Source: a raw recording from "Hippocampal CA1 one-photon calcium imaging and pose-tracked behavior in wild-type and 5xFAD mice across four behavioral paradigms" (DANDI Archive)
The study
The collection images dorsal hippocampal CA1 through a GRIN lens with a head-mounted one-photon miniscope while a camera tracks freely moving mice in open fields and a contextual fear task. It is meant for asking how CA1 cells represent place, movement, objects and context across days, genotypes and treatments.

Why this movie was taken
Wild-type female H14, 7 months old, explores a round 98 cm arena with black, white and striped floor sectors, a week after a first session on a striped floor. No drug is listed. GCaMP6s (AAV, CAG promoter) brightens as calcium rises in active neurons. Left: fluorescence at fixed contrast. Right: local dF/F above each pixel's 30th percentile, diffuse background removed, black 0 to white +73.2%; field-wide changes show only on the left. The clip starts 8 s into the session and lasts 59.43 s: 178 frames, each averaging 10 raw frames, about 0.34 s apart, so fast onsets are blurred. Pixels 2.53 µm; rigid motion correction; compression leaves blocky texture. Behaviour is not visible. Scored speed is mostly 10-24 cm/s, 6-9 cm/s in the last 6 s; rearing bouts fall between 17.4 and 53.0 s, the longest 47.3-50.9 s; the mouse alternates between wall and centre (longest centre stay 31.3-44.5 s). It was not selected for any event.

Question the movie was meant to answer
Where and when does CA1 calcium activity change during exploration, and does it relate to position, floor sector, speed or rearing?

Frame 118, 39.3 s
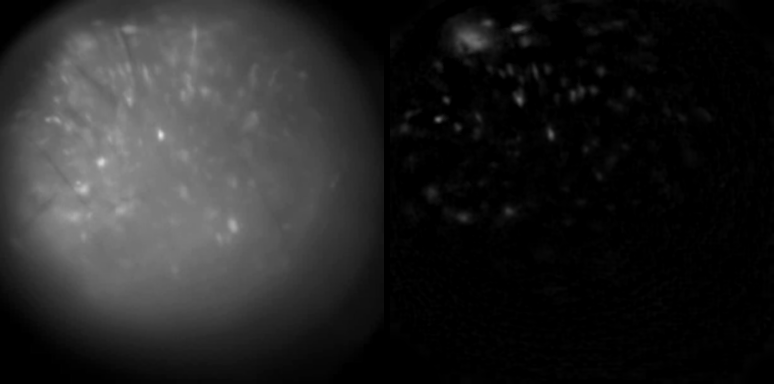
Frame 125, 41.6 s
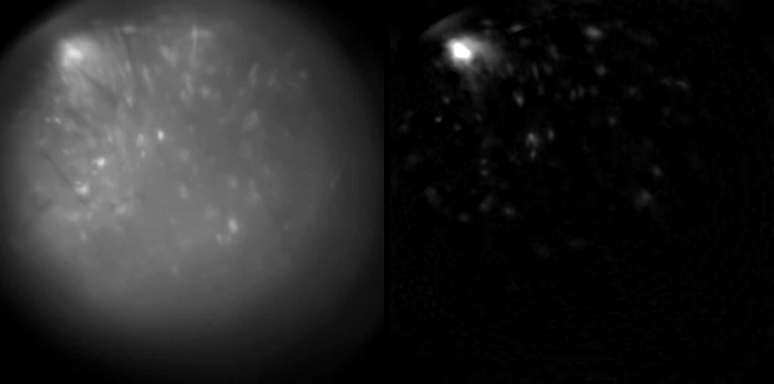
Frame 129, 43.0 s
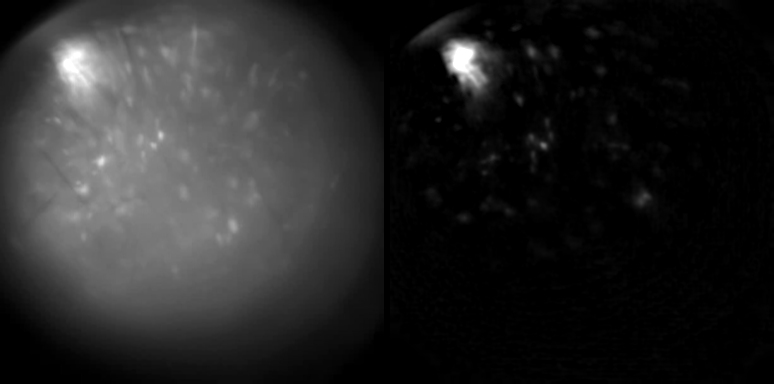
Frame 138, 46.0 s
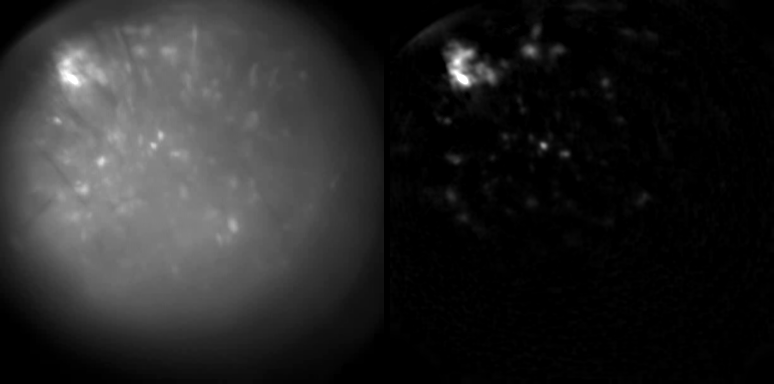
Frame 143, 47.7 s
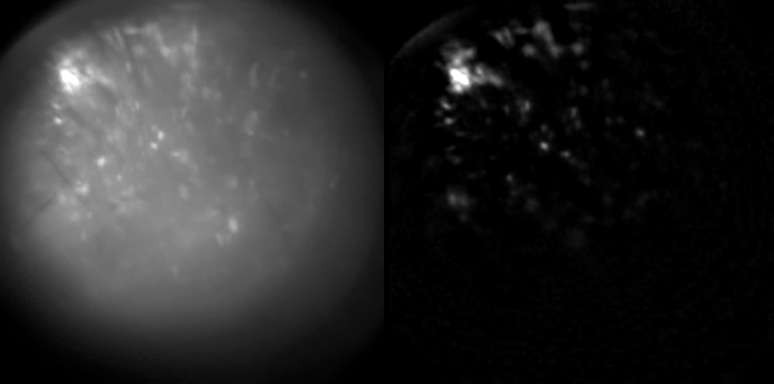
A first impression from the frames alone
The event begins as a structureless glow and only later resolves into strands and then soma-sized foci. Seen: at 38.9-39.3 s the signal is broad and textureless. It holds for about 2 s, then a core forms at its side, strands appear at 42.3-43.0 s, and compact foci separate from 45.7 s and most clearly by 52-54 s. Inference: the source may change with time, for example neuropil, astrocyte or out-of-plane cells first and in-focus somata later, or the event may travel in depth towards the focal plane. The low plateau before ignition could be a precursor phase. Saturation and scattered light can hide foci at the peak, but the early dim glow is not saturated.

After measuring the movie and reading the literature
A slow calcium wave moves from haze to cells
In one event in one mouse, a patch of haze at the edge of the hippocampal image did not sharpen into cells; the activity moved about 130 micrometres inward and switched on visible spots roughly in order, much like the slow calcium "microwaves" reported after viral delivery of calcium sensors.

First, the limits. This is one event in one mouse. Cause, cell type and depth could not be tested, and the full sequence was absent from 5 of 5 other movies.

The first reader saw a glow at the lens margin turn into strands and then soma-sized spots. That order is real. A smooth, dim, unsaturated patch appears at frames 113-115, a core ignites beside it at 122-126, strands follow at 127-131, and compact foci persist to 160. It was not wholly structureless: one weak peak lay within it.

'Resolves' is misleading, because the foci do not lie under the glow. The centre moves about 130 um between frames 114 and 152, and the glow site fades without becoming the packed foci. During the glow 6 of 6 late foci show no fine signal; they switch on from frame 128 to 150. Across 15 peaks, onset follows position (Spearman 0.73; best direction 0.75, permutation p 0.01), while 0 of 8 controls at other times or places are significant. Averaging ten raw frames (0.34 s) cannot create an order lasting over 7 s, and image shift is 0.05 px or less to frame 130, at most 0.3 px in the frames sampled later. Clipping and the cut-off clip do limit what can be said about peak structure and duration.

The early and late sources therefore differ, as the reader suspected, but lateral recruitment explains it without two cell types. Unshifted blurred foci cannot make the glow; no field-wide refocus is evident; foci elsewhere, defocused by 10-15 um, would be smooth enough. Some sharpening is generic: 92% of 25 isolated cell events show more contrast when falling.

Haze-first is not a rule: 2 of 2 other events at these sites start with foci. H19's local event neither sharpens nor travels far; H23's moving event is made of cells. Also against a wave reading, progression is uneven and the earlier event at this site shows no significant order.

The nearest known result is PMC11265795: confined CA1 microwaves after AAV indicator delivery, 5-25 um/s, recruiting neighbouring cells. This event, at 14-28 um/s, is smaller, uses CAG and is seen with one photon. That the indicator caused it is inference. Neuropil leading somata under GRIN lenses is known in striatum (PMC6338468) and remains a minor rival. The record text read does not mention the event; the descriptor paper was not found. Such events could be mistaken for place or rearing ensembles.

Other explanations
1. Early glow = blurred sum of the same foci at the same place. Rejected: unshifted blur of the late image correlates -0.13 to 0.02 with frames 117-123; fits of 0.86-0.92 need a 35-45 px (89-114 um) shift; 6 of 6 foci show no early fine signal.
2. Focus change at 38-43 s. Not supported: lower-field sharpness 5.11, 5.06, 5.21, 5.12 around frames 112-130; four static cells show no common step, though one rose (0.0323 to 0.0375 at frames 112-124) while another fell. A focus change limited to the lens edge was not tested.
3. Saturation and scatter hide foci. Partly true at frames 128-160 (up to 25% of window pixels clipped); not for the early glow.
4. Generic effect. Contributes substantially: 92% of 25 isolated bright cell events also have more fine structure on the falling half (median 0.35 to 0.55), and most local events do too. The foci site changes more (0.09 to 0.35), by inference because the source moved.
5. Neuropil or dendrites before somata at one place, about 10%: the core window sharpens only 0.10 to 0.13 at matched brightness, and 2 of 2 other events start with foci.
6. Astrocytes first, about 5%: CAG is not neuron-selective; cell type not identified.
7. Travel in depth: an oblique component cannot be excluded.
8. Seizure or spreading depression: judged unlikely (about 3%), but 0.34 s frames hide fast rhythm and recovery is not seen before the clip ends; not tested.
9. Place- or rearing-related ensemble: ignition overlaps rearing at 41.6-42.8 s, but the glow precedes it; n = 1, not tested.

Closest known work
PMC11265795 (opened, passages read) is the nearest. Same: AAV GCaMP6s in CA1, wild-type mice included, confined waves recruiting neighbouring cells, 200-300 um, 5-25 um/s; broader in stratum oriens than pyramidale, attributed there to concomitant neuropil activation. Differs: synapsin promoter, two-photon; haze-to-foci not described in the passages read. Its Discussion says other promoters cannot be excluded. Left as new: one probable example with CAG under a one-photon miniscope, and its haze-first appearance.
PMC6338468 (opened, passages read). Same: GRIN one-photon GCaMP6s, neuropil rises about 2 s before somatic events and decays faster. Differs: striatal cholinergic neurons, network-wide, no travelling patch.
PMC4770289 (not opened; abstract opening): large CA1 calcium flashes after kainate; differs by drug and scale.
PMC10998915 (not opened; abstract opening): viral GCaMP6s in dentate gyrus causing seizures; same caution, different event.

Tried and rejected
Unshifted blur template (rejected). Shared refocus (no support). Brightness-matched sharpening as evidence for a source change (also in isolated cells). NMF as proof of two sources: ordered components, but a moving source gives these too; k=3 leaves 17% and k=5 12% error. Event-search hits at the border (H14 S1, H07) and speed fits with low R2 were not used as evidence. Glow-window fine-pattern correlations were not used: cells unrelated to the event probably dominate them.

